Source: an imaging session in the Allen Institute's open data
# When a picture disappears: a burst, a pause and a rebound through the depth of mouse visual cortex

In this column of primary visual cortex, the end of a picture is an event in its own right. About 40 ms after the picture vanishes, a thin sheet of neurons fires a burst. These cells mostly signal the removal of pictures whose arrival they had ignored. Activity then drops at every depth for about a tenth of a second. If the mouse is standing still, the column surges back in front of a blank screen and, more often than not, falls quiet a second time. If it is running, activity merely recovers.

The bursting sheet is also the first to answer when a picture appears, and cells only 40 µm below it take twice as long. All of this comes from one session in one mouse. Results from other work are attributed, and the mechanisms offered are interpretations.

## The circuit and the experiment

Visual signals reach the cortex from the thalamus. In the standard account they arrive mainly in layer 4, pass up to layers 2 and 3, and descend to the large output cells of layer 5. Inhibitory neurons limit each step, and arousal changes how both thalamus and cortex respond.

The mouse, a six-month-old female, carried the calcium indicator jGCaMP8s in neurons of all kinds, tethered to ribosomes to concentrate it in cell bodies. Excitatory and inhibitory cells are therefore mixed, and most are presumably excitatory. A two-photon microscope followed 3,384 cell bodies in eight stacked planes, each 400 µm wide, at nominal depths of 44 to 309 µm. Activity is given as ΔF/F, the percentage change in fluorescence. Each cell was sampled every 93 ms, but the samples fell at different moments in different flashes, so averages resolve much finer timing. Absolute latencies are uncertain by about 20 ms.

The mouse was at an early natural-image stage of training on a change detection task. One of eight photographs flashed for 250 ms, followed by 500 ms of grey, and repeated until another replaced it. Licking after a change earned water. The hour held 4,804 flashes and 234 changes, 14 of which came with free water and were not scored. Five minutes of grey screen came before and after, and a short film, shown ten times, closed the session.

## One thin sheet answers first

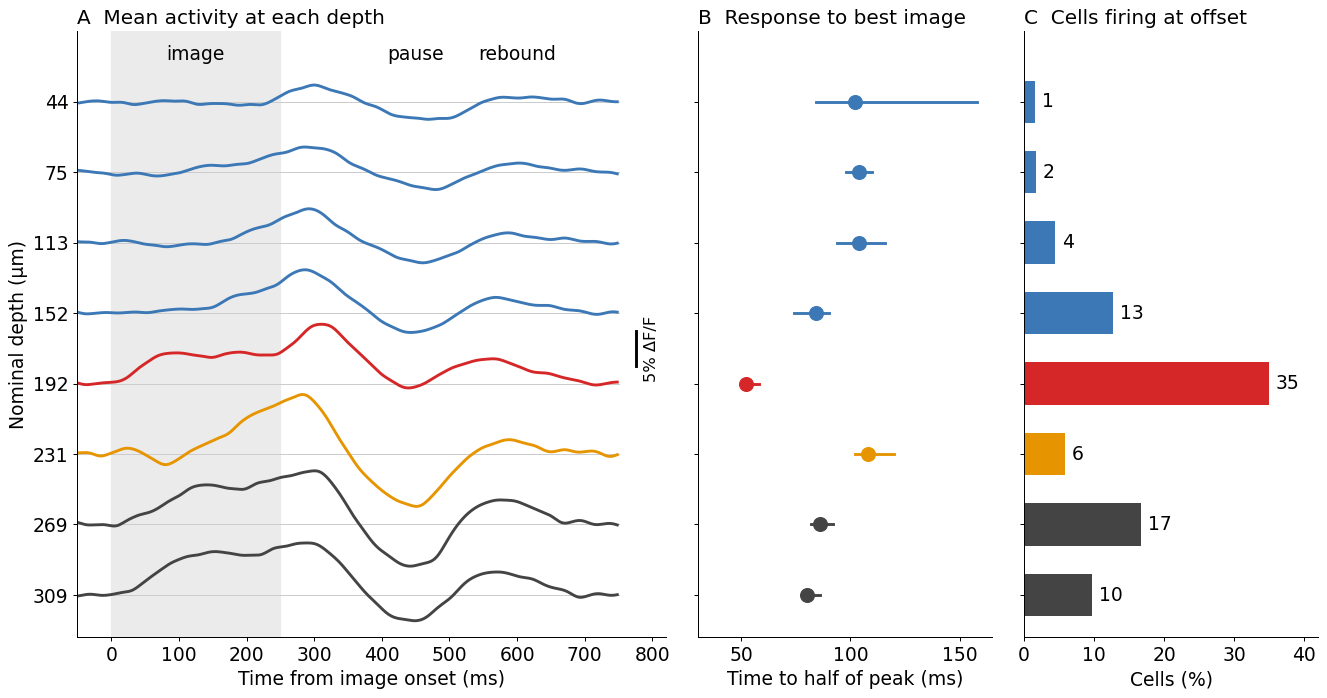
Cells in the plane at 192 µm reached half of their peak response to their best image in 52 ms (95% interval 50–58; panel B). Cells at 152 µm, scanned at the same instant, took 84 ms, and those nearer the surface took just over 100 ms. Below the fast sheet, timing did not follow distance. Cells at 231 µm were the slowest, at 108 ms, while those at 269 and 309 µm were quicker again, at 86 and 80 ms. The sheet also led on changed images and during running, by more than 20 ms in both cases.

The slow cells at 231 µm were far from unresponsive. They had the most spontaneous activity on the grey screen, and 90% of them distinguished among the images. Across the column 81% of cells did so, rising from 55% at 75 µm to 94% in the two deepest planes. The film gave the same gradient, driving 42% of cells with high reliability at 75 µm and over 90% in the deepest planes. O'Herron and colleagues (2020) found a similar rise in responsiveness with depth using gratings.

The likeliest explanation of the timing is that the 192 µm plane cuts through the main zone of thalamic input. Its cells were small and densely packed, as in layer 4, though hardly more so than those in the neighbouring planes. Cell bodies widened from about 10.5 µm there to about 12.5 µm in the two deepest planes, as expected on entering layer 5. Those deep cells may owe their head start to thalamic input of their own, as deep cells do in rat whisker cortex (Constantinople and Bruno, 2013). The slow band between would then depend more on input from other cortical cells.

These layer names are a guess. The nominal depths are much shallower than the usual positions of layers 4 and 5, so the guess requires compressed tissue or an understated depth scale. No anatomical marker was available to settle it.

## The fast cells prefer different pictures at offset

In the fast sheet, 211 of 604 cells (35%) fired when at least one image disappeared, meaning a reliable jump of more than 10% ΔF/F from one sample to the next. Only 13% did so in the plane above and 6% in the plane below, and just 3% in the three shallowest planes (panel C above). The deepest planes held a second, smaller concentration of 10–17%. Subtracting all the glow of the surrounding neuropil, the mesh of axons and dendrites, left these shares almost unchanged. Onsets still recruited more cells: by the same standard, 46% of the sheet and 29% of the whole column, against 13% of the column at offset.

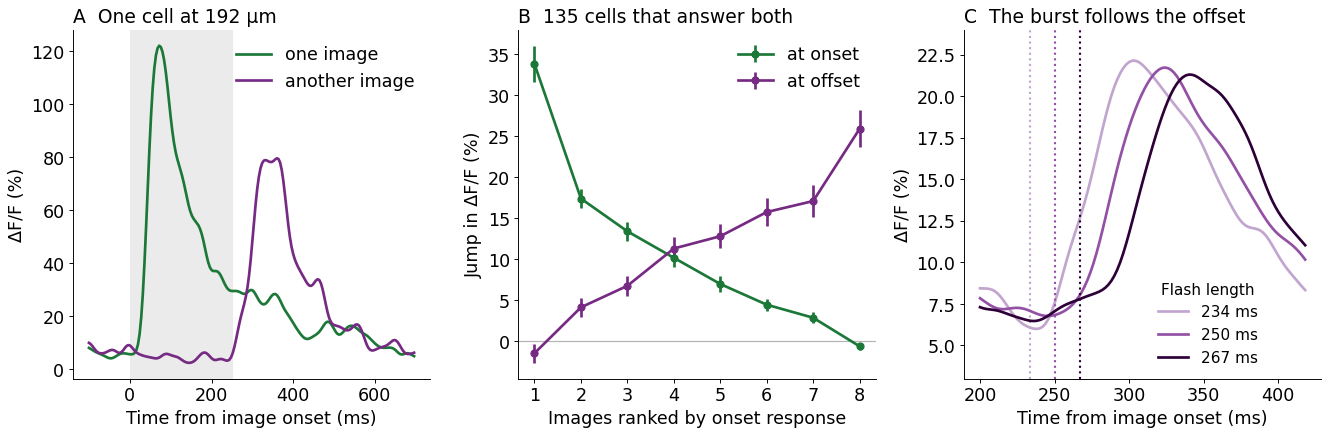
A burst at this moment could be a late response to the image's arrival. An accident of the display rules that out. Some flashes lasted one video frame less or more than intended, giving lengths of 234, 250 and 267 ms. The burst reached half height at 274, 290 and 308 ms, always about 40 ms after the image ended (panel C).

Of the offset cells in the sheet, 135 also fired sharply at the onset of some image, but their favourite image was almost never the same (panel A). Only 3 of the 135 had the same favourite at onset and offset, where chance would give about 17. A cell's best onset image raised its fluorescence by 34% on arrival and produced no jump on leaving. Its worst onset image did nothing on arrival and gave a 26% jump on leaving (panel B, with images ranked on separate flashes).

Onset and offset preferences were each highly repeatable, with correlations above 0.9 between halves of the data, yet they correlated with each other at −0.59. Fading calcium from an onset response exaggerates this figure and the slope in panel B. Allowing for the signal to halve between samples leaves −0.40, and firing inferred from the calcium signal gives −0.26. The sheet's preferences thus reverse only in part. Among offset cells in the deepest planes, no reversal remained once fading was allowed for.

A reversal is expected of the simple cells described by Hubel and Wiesel (1962), which have separate regions excited by light and by dark. A picture that puts dark where the cell wants light gives it nothing. The return to grey is then a brightening in just the right place, and the cell fires. Receptive fields were not mapped here, so this mechanism is inferred.

Each picture thus evokes two different patterns of activity. A linear readout of the sheet's offset bursts named the departed image on 90–95% of held-out flashes. A readout trained on onsets and applied to offsets managed about 20% at best, against 12.5% by chance.

## The whole column then pauses

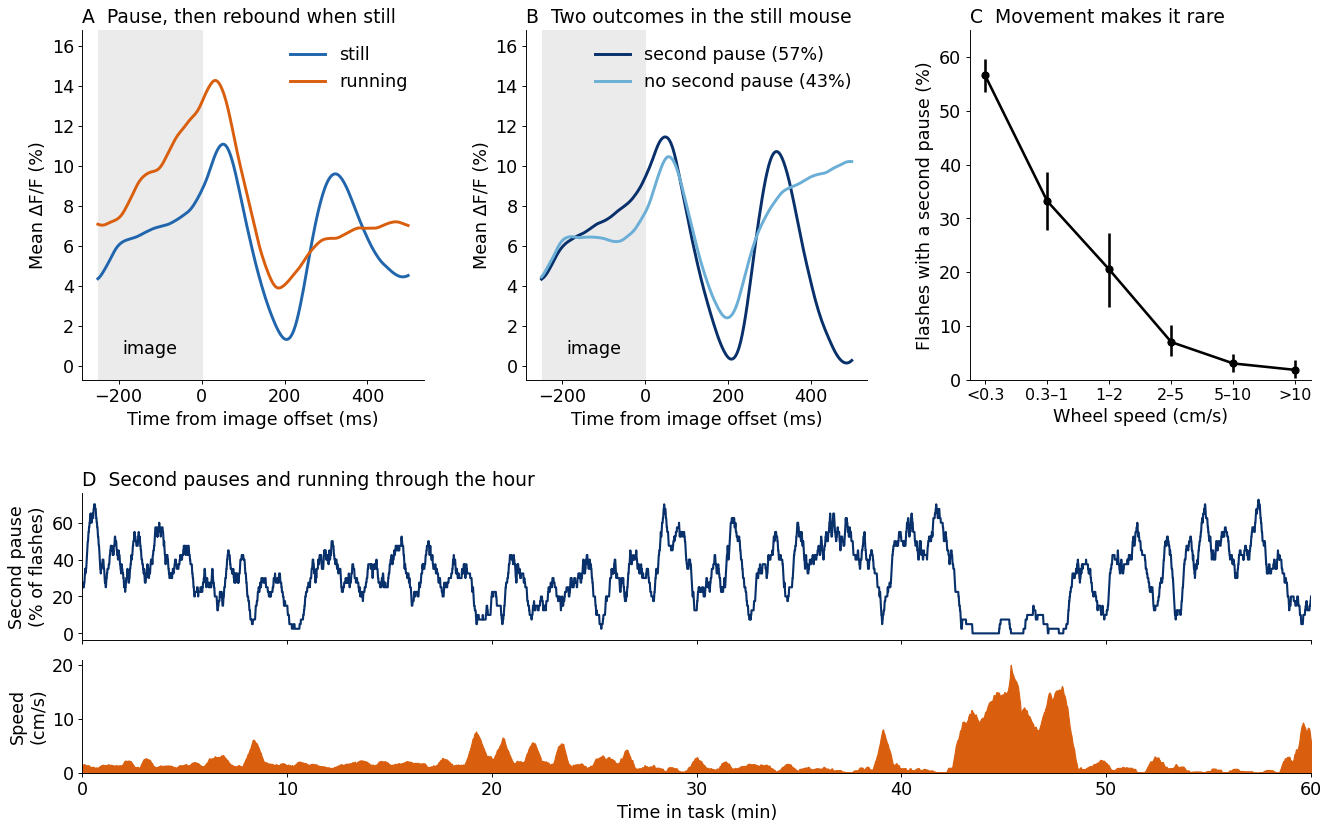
After the burst, activity fell at every depth, and fluorescence reached its lowest point about 200 ms after the image ended (panel A). Inferred firing stayed below half its grey-screen level from about 110 to 220 ms after offset, and bottomed out at 28%. Over a whole flash cycle it averaged 95% of the grey-screen level. The flashes therefore seem to rearrange the column's activity in time much more than they add to it.

During the pause, 53% of cells fell reliably below their own pre-flash level, and 15% remained above it. The fall was most widespread in the slow band at 231 µm, where it involved 78% of cells. In the fast sheet it involved 35%. Across the column, the cells most active on the grey screen fell furthest.

The pause is tied to the offset: in the deep planes its trough came at 432, 448 and 462 ms after onset for the three flash lengths. Movement does not explain it, since the fall was about as large in the still mouse as in the running one (2.5% and 2.9% ΔF/F below the pre-flash level). With all neuropil glow subtracted, 48% of cells still showed it.

One possible cause is that the offset burst recruits inhibitory neurons, which then silence the column. The data give this no direct support. The burst varied almost twofold among the images without reliably deepening the pause, although eight images make a weak test. Inhibition might saturate, or the pause might have another source, such as a brief lull in the thalamus. Calcium imaging cannot tell added inhibition from withdrawn excitation.

## The still brain rebounds, and often pauses again

When the mouse stood still, the pause ended in a second wave that peaked about 325 ms after offset. Mean fluorescence climbed from 1.4% in the trough to 9.6%, above the grey-screen level of 8.1% and close to the 11.0% reached just after the image ended. Measured against the average level to which it then subsided, this rebound was 4.0% ΔF/F and was reliable in 56% of cells. During running, activity simply recovered to a plateau, and only a few per cent of cells rebounded.

That average blends two distinct outcomes (panel B, with flashes sorted using separate cells). After 57% of flashes in the still mouse, the rebound collapsed into a second pause, as deep as the first and shared by every plane. Inferred firing fell to about 15% of its grey-screen level. After the other 43%, activity rose and stayed high until the next picture.

Very little movement was needed to tip the balance. The second pause followed 33% of flashes at wheel speeds of 0.3–1 cm/s, 7% at 2–5 cm/s and 2% at higher speeds (panel C). It all but disappeared during a five-minute run late in the session and returned afterwards (panel D). The contrast between stillness and movement held for all eight images and in each third of the hour. It also held in 67 of the 71 series of a single repeated image that contained both states.

The rebound is unlikely to be anticipation of the next flash. It shifted with the end of the preceding image and was usually cut off before the next one arrived. In the still mouse, the second pause was also more common after the first flash of an image (85%) than after repeats. Nor does it simply mark a mouse that has given up. It followed 61% of still flashes in the first 20 minutes, when she licked eagerly, and 52% in the last.

The two peaks lie about 270 ms apart, as do the two pauses, equivalent to a rhythm of 3.7 Hz. Electrical recordings in mouse visual cortex show a 3–6 Hz rhythm that favours immobility and is often triggered by stimulus offset, with cells hyperpolarised between bouts of spikes (Einstein and colleagues, 2017; Senzai and colleagues, 2019). The pauses and rebound are probably the opening cycles of that rhythm, interrupted by the next picture. A plausible source is the thalamus, whose cells fire rebound bursts after inhibition and do so less when arousal depolarises them.

In this mouse the sequence comes apart, because running spares the first pause and removes what follows. That dependence on stillness is sharper than reported for the related rhythm evoked by familiar stimuli, which can persist during movement (discussed by Gao and colleagues, 2021).

## Upper cells fade with repetition more than deep cells

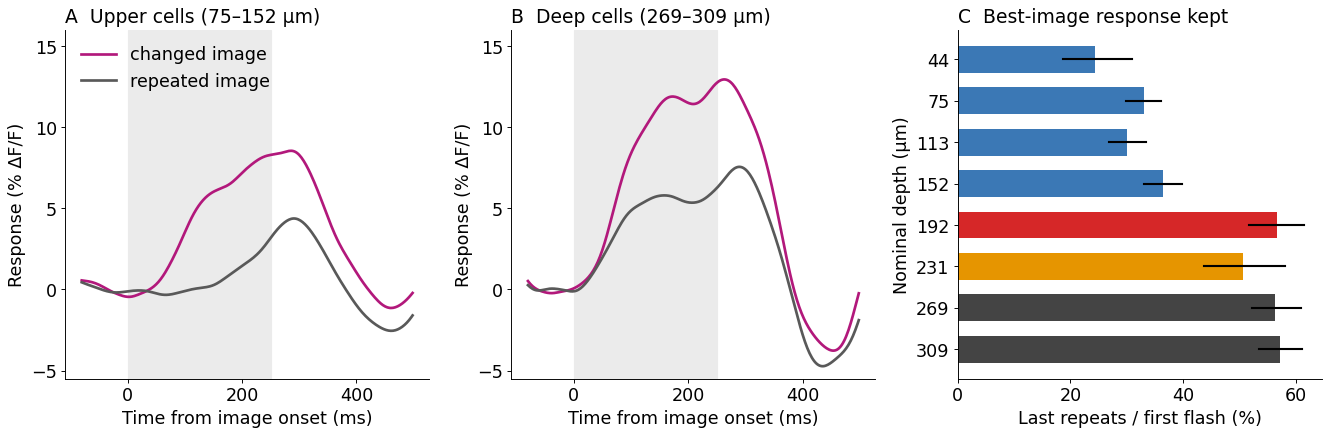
Averaged over all cells at 75–152 µm, a repeated image raised fluorescence by only 0.8% while it was on the screen. A changed image raised it by 5.3% (panel A). In the two deepest planes the figures were 5.1% and 9.9% (panel B). A change thus added nearly the same amount at both levels, but in the upper planes that addition was almost the entire net response. In the still mouse, much of the deep cells' average rise was recovery from the preceding second pause. During running the contrast was milder, with repeats and changes giving 1.9% and 6.8% in the upper planes and 4.4% and 8.0% in the deep ones.

The flat upper average hides a minority of cells that kept responding, balanced by others that were suppressed. They went on reporting the picture: a readout of 500 upper cells named the image on 84% of later repeats, against 98% for as many deep cells.

Even the responsive cells faded quickly, however. By the last repeats of their best image, upper cells kept 33% of their first response, against 57% in both the fast sheet and the deep planes (panel C). Most of the loss came between the first and second flash. Calcium left over from earlier flashes inflates these losses. Against a fixed baseline, the shares kept were 50% in the upper cells, 62% in the sheet and 75% in the deep cells, so the upper cells still faded most.

Fading of this kind can act as a memory of the last picture. Hu and colleagues (2021) showed that a model with depressing synapses can solve this task. The depth profile here suggests that some fading is already present in the fast sheet and that more is added on the way to the upper layers. The deep cells largely escape this extra loss, which again hints that they do not simply relay the layers above.

## The change signal outlasts the mouse's interest

The mouse's behaviour shifted greatly over the hour. In the first 20 minutes she caught 25 of 28 changes, but also licked at 30% of the repeated flashes that could have been changes. In the next 20 minutes she caught 36 of 91, with licks at only 6% of repeats. In the last 20 she caught 5 of 101.

The column went on registering changes. A linear readout, tested on stretches of the session it had not seen, flagged 94% of the changes she caught and 79% of those she missed, while mistaking 8% of repeats for changes. It still flagged 76% of the misses in the final 20 minutes. Most misses therefore seem to arise beyond this circuit, perhaps from waning thirst.

The cortex was not wholly indifferent to her state. The extra response to a change shrank from 6.0% to 3.5% ΔF/F between the first and last thirds. Caught changes also evoked slightly more activity than missed ones, 8.0% against 6.4%. That difference survived allowance for image, time and running (p = 0.04), but was not reliable within the middle period, when hits and misses were interleaved. It may reflect arousal more than the decision itself.

## Preferences are scattered in space and shift with time and state

Neighbouring cells shared little. A selective cell's pattern of responses to the eight images correlated at 0.88 with its own pattern on other flashes. It correlated at only 0.13 with cells 15–50 µm away in the same plane, and at 0.10 with cells more than 200 µm away. A similarly slight advantage linked cells stacked above one another more than 100 µm apart in depth (0.10, against 0.08 for laterally distant pairs). Both advantages exceeded every shuffle of cell positions, and they may just reflect the gradual map of visual space across the cortex. Offset cells were scattered almost at random within their sheet. Depth says a good deal about when a cell fires, and position says little about which picture it prefers.

Preferences moved modestly within the hour. Between the first and last 20 minutes the median selective cell's pattern correlated at 0.61, where sampling noise alone would give 0.74. A similar gap remained when only still periods were compared. Strongly responding cells held firmer (0.86 against 0.93). The deepest cells were the steadiest (0.83 against 0.88), and the slow band at 231 µm was the least steady (0.40 against 0.63). The focal planes drifted by no more than 1.5 µm, too little to be a likely cause.

State mattered at least as much as time. Within the last 20 minutes, patterns correlated at 0.6–0.7 between separate periods in the same state, but at about 0.4 between stillness and running. Gaze and pupil size were not available, and a shift in either could contribute to both effects. The population as a whole withstood these changes: a readout trained on the first 20 minutes named the image on 97% of flashes in the last 20.

## What the column does

This patch of cortex treats a flashed picture as two events. A narrow sheet marks arrival and departure quickly, with partly opposed patterns of activity. The cells above it emphasise what has just changed, and the deep cells keep a steadier report of what is there. After each departure the column pauses, and the animal's movement predicts how likely it is to rebound and pause again. The grey gap between pictures is therefore an active period for the circuit. One session cannot show whether training built the rebound, or whether it helps or hinders the comparison of one picture with the next.

